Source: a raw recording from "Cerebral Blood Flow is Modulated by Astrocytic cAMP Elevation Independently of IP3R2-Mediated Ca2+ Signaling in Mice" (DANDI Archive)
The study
The authors ask whether a rise in cAMP in mouse cortical astrocytes, which wrap blood vessels, changes vessel diameter, and whether this needs calcium release through IP3R2. bPAC, an adenylyl cyclase that makes cAMP under blue light, is expressed in astrocytes by AAV.

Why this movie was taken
It is one of many recordings from bPAC and control mice given a 1 s blue-light pulse. This mouse is an awake 12-week male; the metadata list the IP3R2 line (B6.129S4-Itpr2^(tm1Kmik)), but whether it is a knockout is not stated. Somatosensory cortex is viewed from above with a one-photon macroscope. Albumin-mScarlet labels plasma, so surface vessels are bright. Left: fluorescence. Right: smoothed change from the first 14 s, -5% (black) to +5% (white). Bright lines along both walls of a vessel mean widening, dark lines narrowing, one of each movement. Light is on 14.2-15.2 s; dimming of all vessels then is light leak. Excerpt 0-89.4 s, 150 frames about 0.6 s apart, each averaging 3 raw frames. Small sideways shifts and broad brightness changes were corrected; slow, even brightening of all vessels can be background bleaching. Scale not recorded.

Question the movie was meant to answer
Does the diameter of surface vessels change after the blue-light pulse, and if so in which vessels, in which direction and when?

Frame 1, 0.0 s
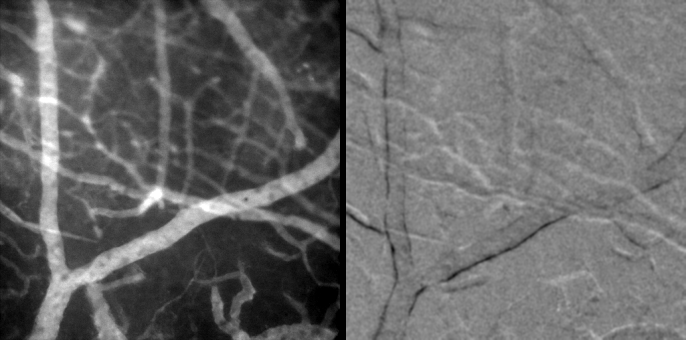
The pial vessels feed and drain this patch of somatosensory cortex. Plasma albumin-mScarlet outlines their lumens, so the astrocytes themselves are not seen. The large Y is probably arteriolar: its stem, trunk and second limb are fairly straight and smooth-walled, and the trunk bears a slender twig whose two arms end bluntly, as arterioles do where they dive into cortex. The thinner vessel crossing the trunk is probably a vein, because several winding feeders converge on it. Flow direction is not visible to prove either. Arterioles are ringed by contractile smooth muscle that sets their diameter, whereas veins have little and follow pressure and volume more passively. Astrocyte endfeet wrap vessels within the cortex and line the brain surface beneath the pial ones, where they can release vasoactive signals. The coming blue pulse should make bPAC raise astrocytic cAMP; the test is whether vessel tone follows.

The light is still off, so this is the resting state, but rest is not static in an awake animal. Against the 14 s baseline average, the second limb is about 2-4% narrower, dark along both walls. The trunk is about 2.5% narrower, its lower wall drawn in while its upper wall stays put; a pure shift would have brightened the opposite wall, so slightly higher arteriolar tone is likely. Several thin vessels have bright edges, possibly small spontaneous widening or a small shift. Any response to cAMP must exceed these fluctuations.

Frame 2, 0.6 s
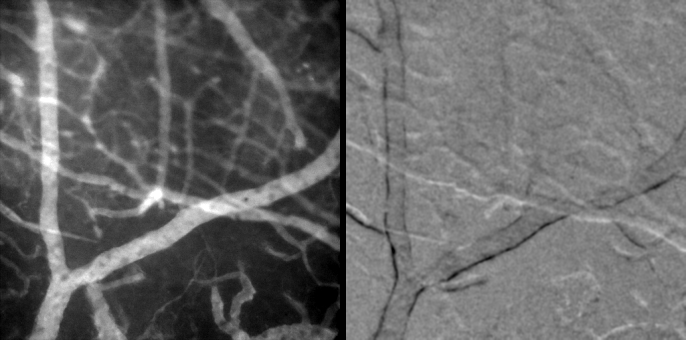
The vessels are still at rest, with the blue light off and no bPAC drive, so what changes here is the animal's own background. The small diagonal branches beside the second limb, probably venous feeders, lose most of the bright edging they had 0.6 s earlier. So quick a loss favours a small tissue shift, perhaps from breathing or a body movement, over the widening I raised before.

The long crossing vessel, probably a vein, now has a more continuous bright line, but mainly along its lower wall, so widening is not established. The arteriolar Y stays slightly narrow. The trunk is about 3% below its baseline average, still mostly through its lower wall, and the second limb is 3-5% below with both walls dark. The shared change in connected limbs fits mildly raised smooth-muscle tone, with some displacement making the two walls unequal.

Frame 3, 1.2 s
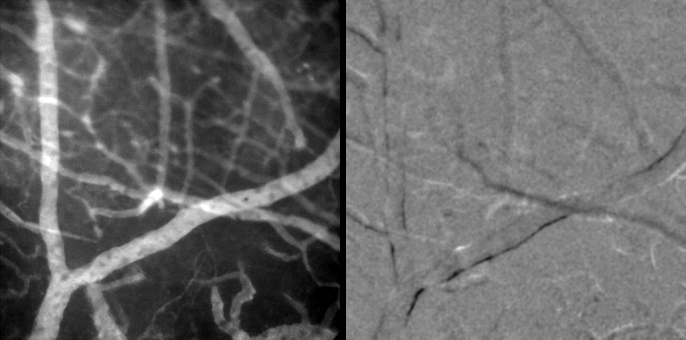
The cortex is still unstimulated, and its background fluctuation has changed form rather than settled. The long crossing vessel and a diagonal branch joining it now dim along the inside of their lumens. The bright line on the vessel's lower wall has largely faded, leaving only a short stretch near the trunk. This argues against the widening suggested earlier. A drop centred in the lumen means less albumin-mScarlet signal from within, not walls closing in. Red cells carry no label and absorb light, so a brief rise in the red-cell share of the blood is one guess; slight flattening or a focus change would look similar. Two vessels farther up dim faintly too.

Beyond the crossing, the trunk's dark edge has switched from its lower to its upper wall, with the lower wall now faintly bright, so this segment has probably been displaced. The second limb's dark walls are weaker and patchier: it and the trunk have eased to within about 1-2% of baseline calibre, so the arteriolar narrowing was brief.

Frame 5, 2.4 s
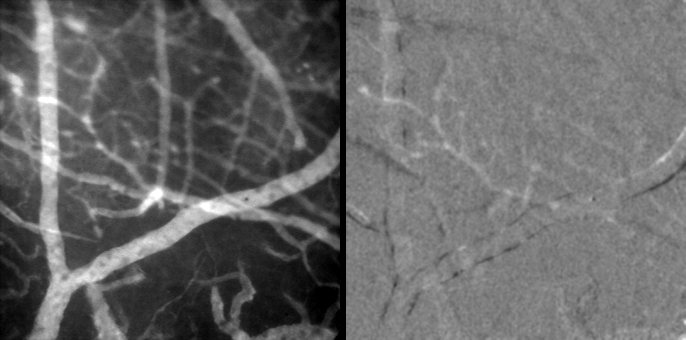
The resting cortex keeps fluctuating without bPAC drive, and the dimming inside the long crossing vessel was a passing episode. Its lumen was still dim at 1.8 s but is now near baseline, while the diagonal branch that joins it, part of which had dimmed too, is slightly bright along its length. Because this change follows connected vessels, it probably reflects something within them, such as a changing ratio of labelled plasma to light-absorbing red cells, more than a focus change across the whole field. In so narrow a branch, however, slight widening would also look like a filled bright line, so a little passive filling remains possible.

The trunk beyond the crossing has flipped again, with its upper wall bright and its lower wall dark, as expected if the brain rocks back and forth. Nearer the Y, the strong dark lower edge has become faint, broken dark lines, and the arteriolar trunk and second limb are within about 1% of baseline calibre, so the early narrowing has relaxed.

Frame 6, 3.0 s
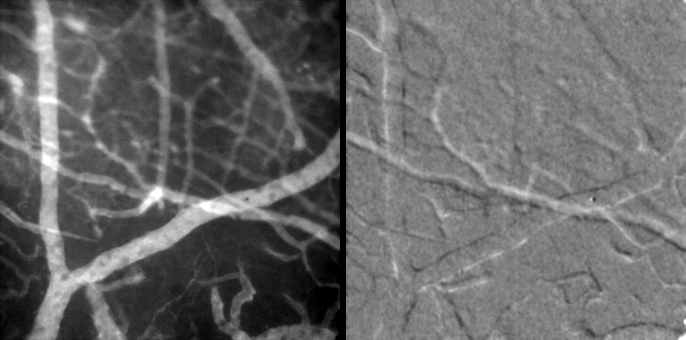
The resting surface vessels now shift relative to one another, before any bPAC drive. Along nearly its whole visible course, the long crossing vessel, probably a vein, gains a bright upper wall and a dark lower one, so it has slid sideways rather than changed calibre. The diagonal branch joining it brightens more strongly than at 2.4 s, mainly as a ridge with a faint dark flank, so displacement explains much of it, though more labelled plasma could add to it.

The trunk shows the opposite pattern, dark above and bright below, and beyond the crossing it has flipped again. The second limb is bright on its outer wall and dark on the side facing the branches. My earlier picture of the brain rocking as one sheet is therefore too simple: the probable vein and the arteriolar Y move differently. They may lie at different depths, or pressure and body movement may deform the surface unevenly. The Y as a whole is at its baseline calibre, so this is movement, not yet a change in arteriolar tone; only the lower part of the second limb is slightly wide, by about 2%.

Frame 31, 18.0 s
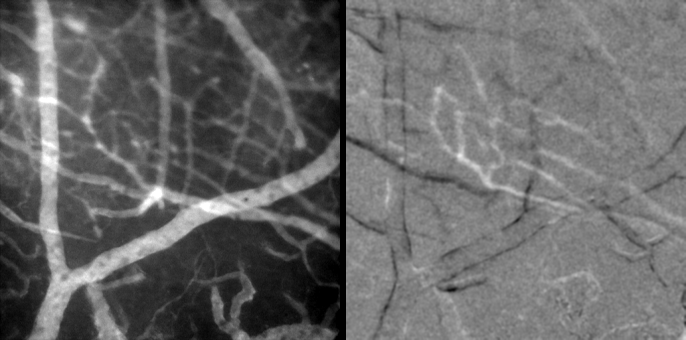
The arteriolar Y dilates twice in this interval, then tightens. Still unstimulated, the trunk, second limb and stem gain bright lines along both walls at 3.6 s, peak at about 4.2-4.8 s some 4-7% above baseline, and return near it by 6.6 s; the trunk's forked twig brightens with them. Speed and spread through connected vessels indicate smooth-muscle relaxation. It follows the tissue shift at 3.0 s, so a body movement probably drove it: locomotion dilates mouse pial arterioles with a latency near 0.6 s [PMC7556878].

The second dilation appears at 14.4 s, during the light, peaks at 15.0 s at 3-6%, and is gone by 16.8 s. The tissue again shifted first, at 13.2 s, before the light. Movement is one cause; blue light alone is another, since it relaxes arteriolar muscle in naive mice [PMC5290324]. The response is no larger than the spontaneous one, so it is not evidence for cAMP. By 18.0 s thin dark paired edges put the Y about 2% below baseline; it was about 1% below at 8-13 s.

The diagonal branch turns from dark at 16.2 s to bright at 18.0 s, and its plasma-rich stream continues beside the dark one from the other limb, as expected in a converging vein.

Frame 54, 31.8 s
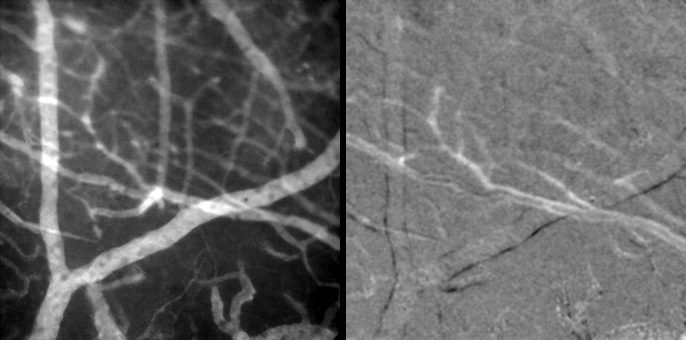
The arteriolar Y stays slightly narrow for most of the 14 s after its dilation, then loosens. The lower second limb is about 3-4% below baseline calibre and the near trunk 2-3%, mainly through its lower wall, while the trunk beyond the crossing is no narrower than at rest. By 31.8 s most of the Y is back within about 1%. Since it was already about 1% below at 8-13 s, the added narrowing is only 1-2%. Smooth muscle rebounding after dilation, fading arousal or cAMP could each cause it; arterioles in one control recording dip by a similar 2-3% over the same period.

In the small drainage tree, the blood changes over the last second or so. Brightness appears in a side feeder and the upper diagonal branch, fills the branch toward its junction, then enters the long crossing vessel as the feeder fades. This order suggests plasma-rich blood converging into a larger vessel, which supports calling it a vein. Beyond the junction, its parallel bright lines are probably side-by-side streams from the two limbs rather than widened walls. The upstream limb had been slightly dark only 0.6 s earlier, too quick for a change of tone, though a small passive contribution remains possible.

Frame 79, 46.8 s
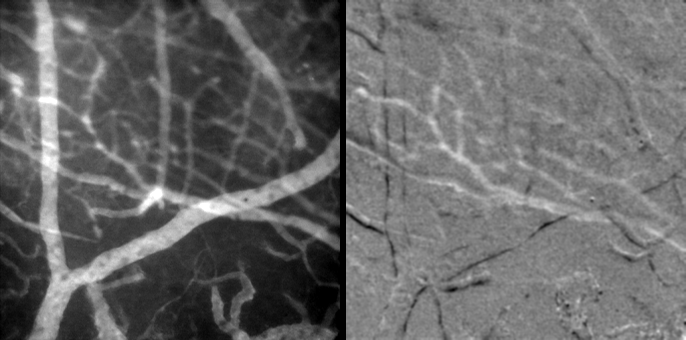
The arteriolar Y tightens again, relaxes briefly and retightens. Around 38-39 s the near trunk is about 4% and the second limb 3-5% below baseline calibre, with the trunk's lower wall drawn in. They then loosen: at 44.4 s the Y averages about 1% above baseline, the upper second limb 2-3%, before dark edges return and it is about 1.5% below by 46.8 s. The trunk beyond the crossing is displaced at 43.8 s, so a small movement may have prompted this short dilation. Such swings in smooth-muscle tone resemble those before the light, and they do not separate a cAMP effect from resting fluctuation.

In the small venous tree, two feeders seem to take turns supplying plasma-rich blood. The diagonal branch and the crossing vessel beyond their junction are bright at 43.8 s. By 45.0 s the diagonal has faded while the upstream limb is bright, and the crossing vessel is filled across its width. Most of that signal is gone 0.6 s later, and by 46.8 s it has partly returned through the diagonal. This alternation supports converging venous flow. So quick a loss argues against a change of wall calibre, though slight passive distension could contribute.

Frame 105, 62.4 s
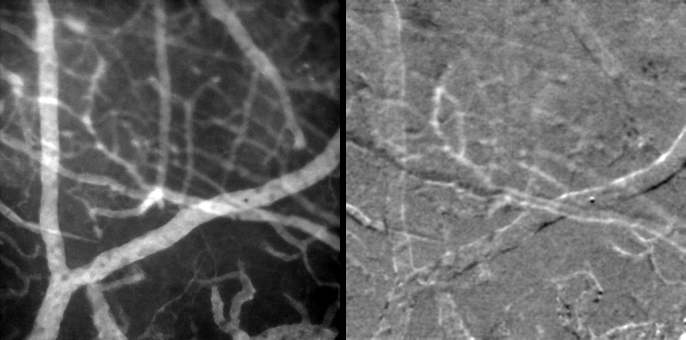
The arteriolar Y dilates a third time, about 45 s after the pulse. Until about 57 s the near trunk is mostly 2-3% below baseline calibre and the lower second limb up to 5%. Then trunk, second limb and stem widen together, reaching 2-3% above baseline at 60.0 s and holding about 1-2% in most segments at 62.4 s. The widening is shared and begins as the vessels shift sideways at about 57-58 s, so arousal or movement probably relaxed the smooth muscle; a late cAMP effect cannot be excluded. Beyond the crossing the trunk's bright upper and dark lower walls show displacement, but its lumen is wider too. The peak is smaller than that of the earlier spontaneous dilation.

The small venous tree again carries blood of changing composition. A dark, probably red-cell-rich stream follows the diagonal branch at 60.0-60.6 s and lies along the side of the crossing vessel where that branch enters. The branch clears first, then its feeders and the branch turn bright at 62.4 s. The crossing vessel's new second bright line arrives with this stream, so it need not mean widening.

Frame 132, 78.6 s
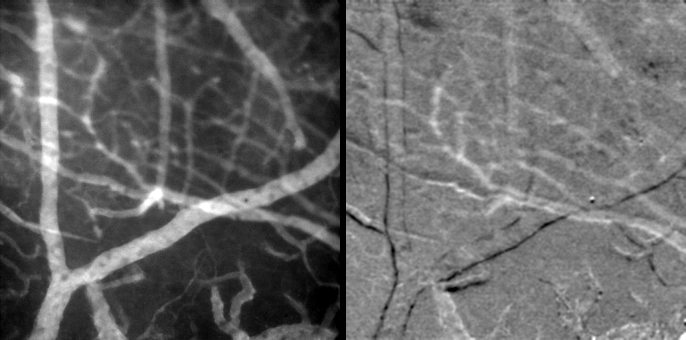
The arteriolar Y regains tone, reversing the dilation of 60-62 s. Most of it stays near or about 1% above baseline calibre until about 69 s, then narrows; from 74 s the near trunk is 2-3% and the second limb 2-5% below, with dark edges along both limb walls. The stem narrows less, by 1-2.5%, and the trunk beyond the crossing stays near baseline. The trunk's lower wall carries most of its change, so its dark edge there is narrowing with some displacement. The shared change in connected limbs suggests smooth muscle returning to its resting tone. This depth was already reached at 0 s, so a late constriction by cAMP remains possible but is not needed.

The small venous tree's feeders alternate again: plasma-rich blood enters the upstream limb at 76.2 s, fills the crossing vessel at 76.8 s, and is replaced as a dark stream follows the diagonal at 77.4 s; the diagonal is bright by 78.6 s. This strengthens the converging-vein reading.

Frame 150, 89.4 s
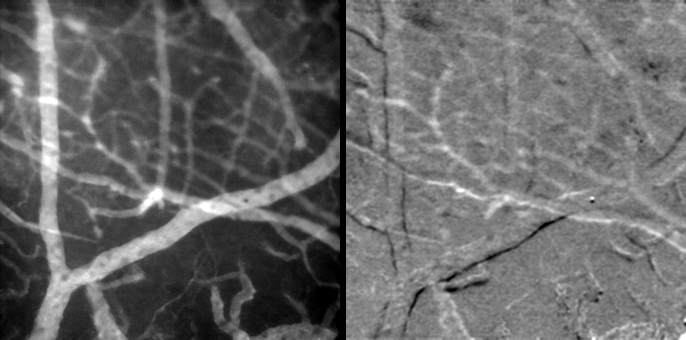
About 74 s after the pulse, the arteriolar Y is still slightly tight. The near trunk remains 2-2.5% below baseline calibre and the stem about 1.5%; the second limb has eased from 2-4% below to about 1-3%, with patchy dark edges. The trunk beyond the crossing is close to baseline. This lies close to the level seen before the light, so it looks like resting smooth-muscle tone rather than a lasting constriction. Reversing edges on the trunk beyond the crossing show that the tissue is also deforming unevenly.

In the small venous tree, plasma-rich blood fills the diagonal branch at 87.0 s, the upstream limb at 87.6-88.2 s, then a side feeder and the diagonal again by 89.4 s. A narrow bright edge persists on the crossing vein throughout. Its far wall lies slightly outward while the near wall has hardly moved beyond the crossing, so the vein may be 2-3% wider as well as displaced, though a plasma-rich margin would look similar.

This recording therefore gives no clear cAMP-driven change in surface vessels; smaller arterioles within the cortex are not tested.

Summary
The large Y of stem, trunk and second limb behaves as a pial arteriole: connected segments and a forked twig widen and narrow together within a second or two. The vessel crossing the trunk behaves as a vein, carrying unmixed streams from converging feeders. Plasma albumin-mScarlet reports lumen position, width and blood composition; astrocytes and cAMP are unseen. At rest the Y dilated 4-7%, peaking at 4.2-4.8 s, before any light. A second dilation began at 14.4 s, peaked at 15.0 s at 3-6% and ended by 16.8 s. The Y was then mostly about 2% narrow until 57 s, with a brief relaxation at 44.4 s, widened 2-3% at 60.0 s and was about 2% narrow again from 74 s. The venous feeders alternately delivered plasma-rich and probably red-cell-rich blood, before and after the pulse. Movement or arousal acting on smooth muscle is the likeliest cause of the dilations.

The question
Surface arterioles do change after the pulse, but nothing ties the change to bPAC. The dilation at 15.0 s is real, two-walled and shared through the Y, yet it is no larger than the spontaneous one. In two control mice arterioles widen by about 12-17% at 15.6-16.2 s, and a second recording of this mouse shows no such dilation. Blue light alone relaxes arterioles, but not veins, in naive mice [PMC5290324], and a startle would also dilate them. The later narrowing averages 1.8% over 18-56 s, against 1.0% below baseline just before the light, and a control arteriole dips similarly. The vein shows no clear pulse-linked change of calibre. Small responses, intracortical arterioles and the need for IP3R2 cannot be judged from one recording.

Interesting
First, the stream alternation repeats about every 3.0 s, here and in the second recording of this mouse, with a longer dark interval around 58-62 s. The diagonal's stream fills one side of the crossing vein and the upstream limb's the other. Feeders may take turns through fluctuating upstream resistance. I am confident of the alternation, but less of its frequency, since 0.6 s sampling could alias breathing. Fast imaging of labelled red cells with respiration recording would test this.

Second, tissue shifts at 3.0 s and 13.2 s each precede a dilation by about a second, and another begins with the dilation leading to 60 s. This fits movement-evoked arteriolar relaxation; locomotion dilates pial arterioles within about 0.6 s [PMC7556878]. The second shift starts before the light, so even the post-pulse dilation may be partly behavioural. Confidence is moderate; compare locomotion, whisking and light-only trials.

Third, the crossing vein's persistent bright edge largely disappears around 62-70 s, then returns, yet its measured width stays about 2-3% above baseline throughout. Displacement probably resets while slight widening, or a plasma-rich margin, persists. Confidence is low; depth-resolved two-photon cross-sections would separate these.

